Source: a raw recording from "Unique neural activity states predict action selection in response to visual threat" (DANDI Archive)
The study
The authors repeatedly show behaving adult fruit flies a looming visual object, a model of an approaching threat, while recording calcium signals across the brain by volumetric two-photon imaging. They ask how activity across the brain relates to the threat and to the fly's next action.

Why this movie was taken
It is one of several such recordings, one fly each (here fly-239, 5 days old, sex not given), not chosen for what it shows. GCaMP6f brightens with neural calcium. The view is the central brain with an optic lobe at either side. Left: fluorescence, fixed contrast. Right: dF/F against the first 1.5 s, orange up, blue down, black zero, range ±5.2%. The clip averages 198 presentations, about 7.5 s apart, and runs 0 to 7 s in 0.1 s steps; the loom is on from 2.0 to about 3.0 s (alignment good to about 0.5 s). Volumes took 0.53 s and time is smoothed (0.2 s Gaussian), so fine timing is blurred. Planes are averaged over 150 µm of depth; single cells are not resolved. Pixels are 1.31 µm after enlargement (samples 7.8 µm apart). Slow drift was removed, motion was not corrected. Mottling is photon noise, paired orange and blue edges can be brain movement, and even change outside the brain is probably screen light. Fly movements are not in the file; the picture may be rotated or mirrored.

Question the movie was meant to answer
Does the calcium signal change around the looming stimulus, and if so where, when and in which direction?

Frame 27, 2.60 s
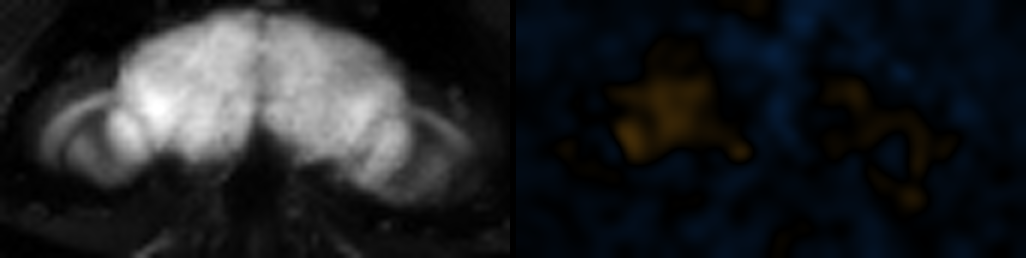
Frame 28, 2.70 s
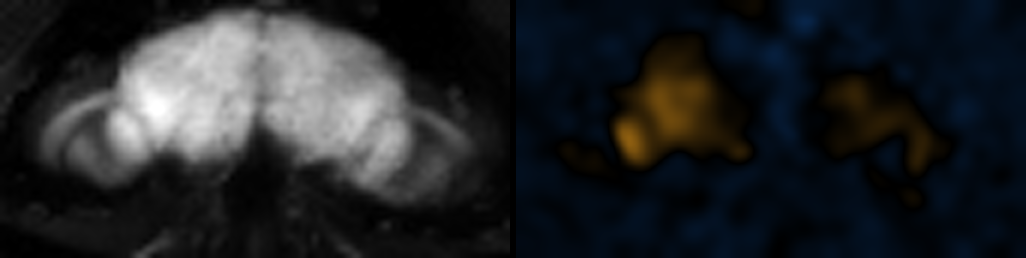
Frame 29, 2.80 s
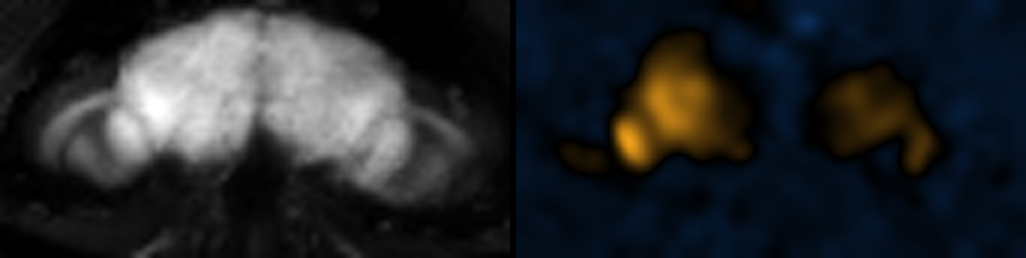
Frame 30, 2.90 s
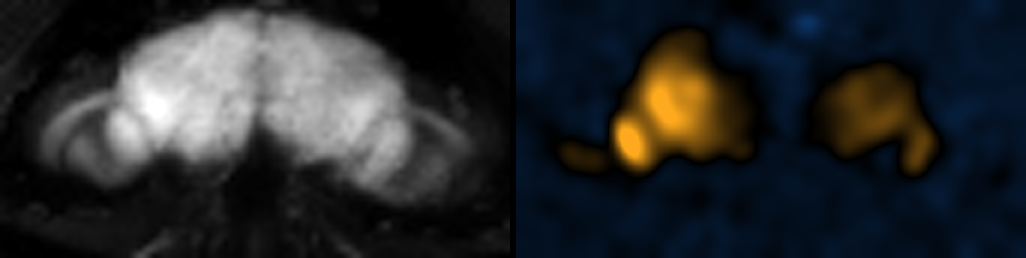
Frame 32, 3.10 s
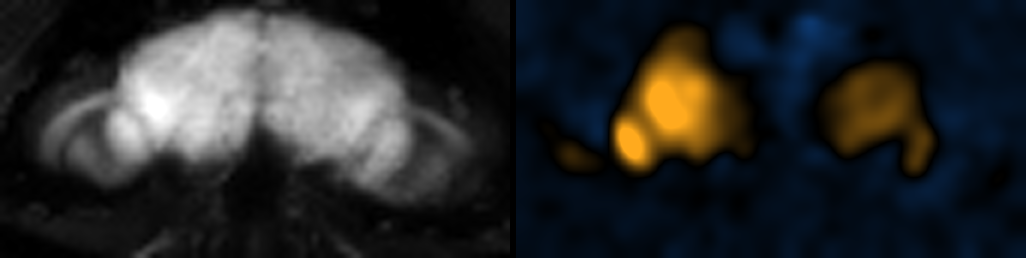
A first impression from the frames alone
Upper medial brain falls below baseline while the looming response is still rising. Frames: the fall builds from about 2.4 to 2.6 s and reaches about a third of the display range near 2.8 to 2.9 s. It keeps deepening after 3.1 s, when the tissue-free surroundings are already brightening again, and then extends down the midline. The surroundings dim much less and recover earlier, so stray screen light cannot be the whole cause. Inference: inhibition recruited by the loom, or less ongoing activity as the fly pauses, could lower calcium there while visual pathways are excited. Movement in depth remains possible, and the notes report a broad decrease in only one of four other flies.

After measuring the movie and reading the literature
Middle upper fly brain dims after looming threat
In one of five flies, averaged over 198 looming presentations, the upper middle of the brain dimmed by about 1.3 to 1.6 percent, mostly as the visual response peaked and faded; the other four flies did not show a dip of that strength there, and brain movement in depth has not been excluded.

What could not be tested comes first: the file has no fly movements, single trials, red reference or depth registration, so cause and mechanism are open.

As the object looms, the lower lateral brain on both sides brightens, as expected of loom-sensitive visual pathways, peaking at 3.0 s on the left. The first reader saw the upper brain beside the midline dim meanwhile. In this fly a dip is there, but mostly later and less local than claimed, and it occurs in 1 of 5 flies.

Stray light is not the whole cause. The surroundings lose about 10 raw counts at 2.9 s and are nearly recovered by 3.4 s, when the upper medial boxes are still about 35 counts down. After subtraction they bottom out at -1.28, -1.64 and -1.46%, two to three times their largest quiet dip. Moving the boxes, 24 of 30 left and 27 of 30 right placements pass 1.5 times the quiet minimum, against 0 of 240 in four other flies. Against this, patches searched over the whole brain, edges included, fall as much at quiet times.

The claim that the fall comes while the visual response rises is not established. Before 3.0 s, only 9 of 30 left and 16 of 30 right placements leave their quiet range, and none of the three boxes does if stray light in tissue is twice that outside. The signal drifts down from 1.1 s. Smoothing and slow volumes blur the order.

The dip is wide: non-responding interior falls 1.16%, and both medulla boxes fall about 2%. In-plane shift is at most a tenth of a display pixel, and removing it changes little. Sharpness drops 1.6% at 3.0 s, outside its quiet range, which favours some movement; but it is normal again at the trough, and fly-241 loses as much without a dip. Movement in depth remains a serious rival, and depth averaging could turn it into dimming.

Fly-242 has a clear broad late dip elsewhere and fly-240 a weak one; flies 241 and 234 have none. Inhibition of one fixed region should have recurred in place.

The leading reading, inferred and held at 40%, is a change in brain state after the threat. Walking raises activity in most of the fly brain, so a pause would lower it; many pars intercerebralis cells are quieter during running, so a run could also dim this site. What is left as new is a loom-locked dip in one fly. The dataset description does not mention it; the paper was not found to read. A red reference with 3D registration, and trials sorted by walking, would decide.

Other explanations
(1) Movement in depth or shape change locked to the fly's reaction: about 35%. For: strong spots at the dorsal rim, midline cleft and lobe edges; site differs between flies (lower rim in 240 and 242); sharpness drops 1.6% at 3.0 s, outside its quiet range. Against: in-plane shift at most 0.10 px; fitted shift and blur barely change the dip; sharpness is back in range at the 3.4 s trough; fly-241 loses as much sharpness (-1.94%) with no dip. Sharpness is an imperfect test because neural signal also changes texture.
(2) Loom-recruited inhibition of upper medial neuropil: about 13%. For: overlaps the excitation; some boxes dip before the peak. Against: 0 of 4 other flies; not region-specific; order not resolved.
(3) Slow fluctuation or baseline choice: about 10%. For: signal already falls from 1.1 s; the 3.4 s pattern correlates 0.29-0.36 with that at 0-0.4 s. Against: trough is 1.8-2.9 times the largest quiet dip.
(4) Stray screen light alone: under 2% for the dip after 3.2 s; it supplies about 30-45% of what is displayed in the boxes at 2.8 s, more if light is stronger within the brain.

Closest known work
Nearest: PMC10495430 (opened by passages). SCAPE imaging in behaving flies; most neurons correlate positively with running, negatively correlated ones concentrate in the pars intercerebralis, including Dilp and Dh44 cells. Same: dorsal midline site (approximate) and decrease. Differs: spontaneous running, cells resolved, no loom. Left as new: only that a dip there is locked to a loom, in 1 of 5 flies, region unidentified.
PMC10168698 (opened by passages): walking raises activity across most regions; some serotonergic activity is inhibited. Same: state-linked, broad, uneven change. Differs: no loom.
PMC6395010 (opened by passages): responses to flashes and odours, global rise on walking, negative parts of component maps set aside. Differs: no loom dip found.
PMC6135764 (opened by passages): flies freeze or flee depending on walking speed. Differs: behaviour and descending neurons; no brain-wide imaging in the passages read.
PMC7744102 and PMC5293491 (search abstracts only): loom-responsive visual projection neurons and targets.

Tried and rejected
Stray light as whole cause: rejected from raw counts, with surround area and scale varied. In-plane shift and blur: fitted out, little change. Sharpness test: blur control worked (-0.44, -2.00, -7.23% for 0.5, 1, 2 px), result mixed. A null over any 40 px patch (minimum -1.56 to -1.64%, as deep as the upper medial trough) was set aside because patches from the whole brain, edges included, were searched; this counts against a claim made for an unselected patch. Automatic cleft detection misplaced fly-242's midline (x 154); redone at x 250. An error stopped the first sharpness script; rerun as a check. Display clipping does not affect negative values (minimum -2.22 of -5.2%). The same decoding recovers the visible loom response. Fly-226 has no stimulus times and was not opened.

COULD PROCESSING MAKE IT? Averaging 150 um of depth can turn small depth movement at the rim or cleft into dimming, and could merge rising and falling layers. Averaging 198 trials can make a few reacting trials look like a constant small dip. The 0.2 s smoothing spreads events in time, enough to create the apparent early start. Subtracting a 0-1.5 s baseline that includes recovery from the previous loom affects size. None of these could be tested from the excerpt.

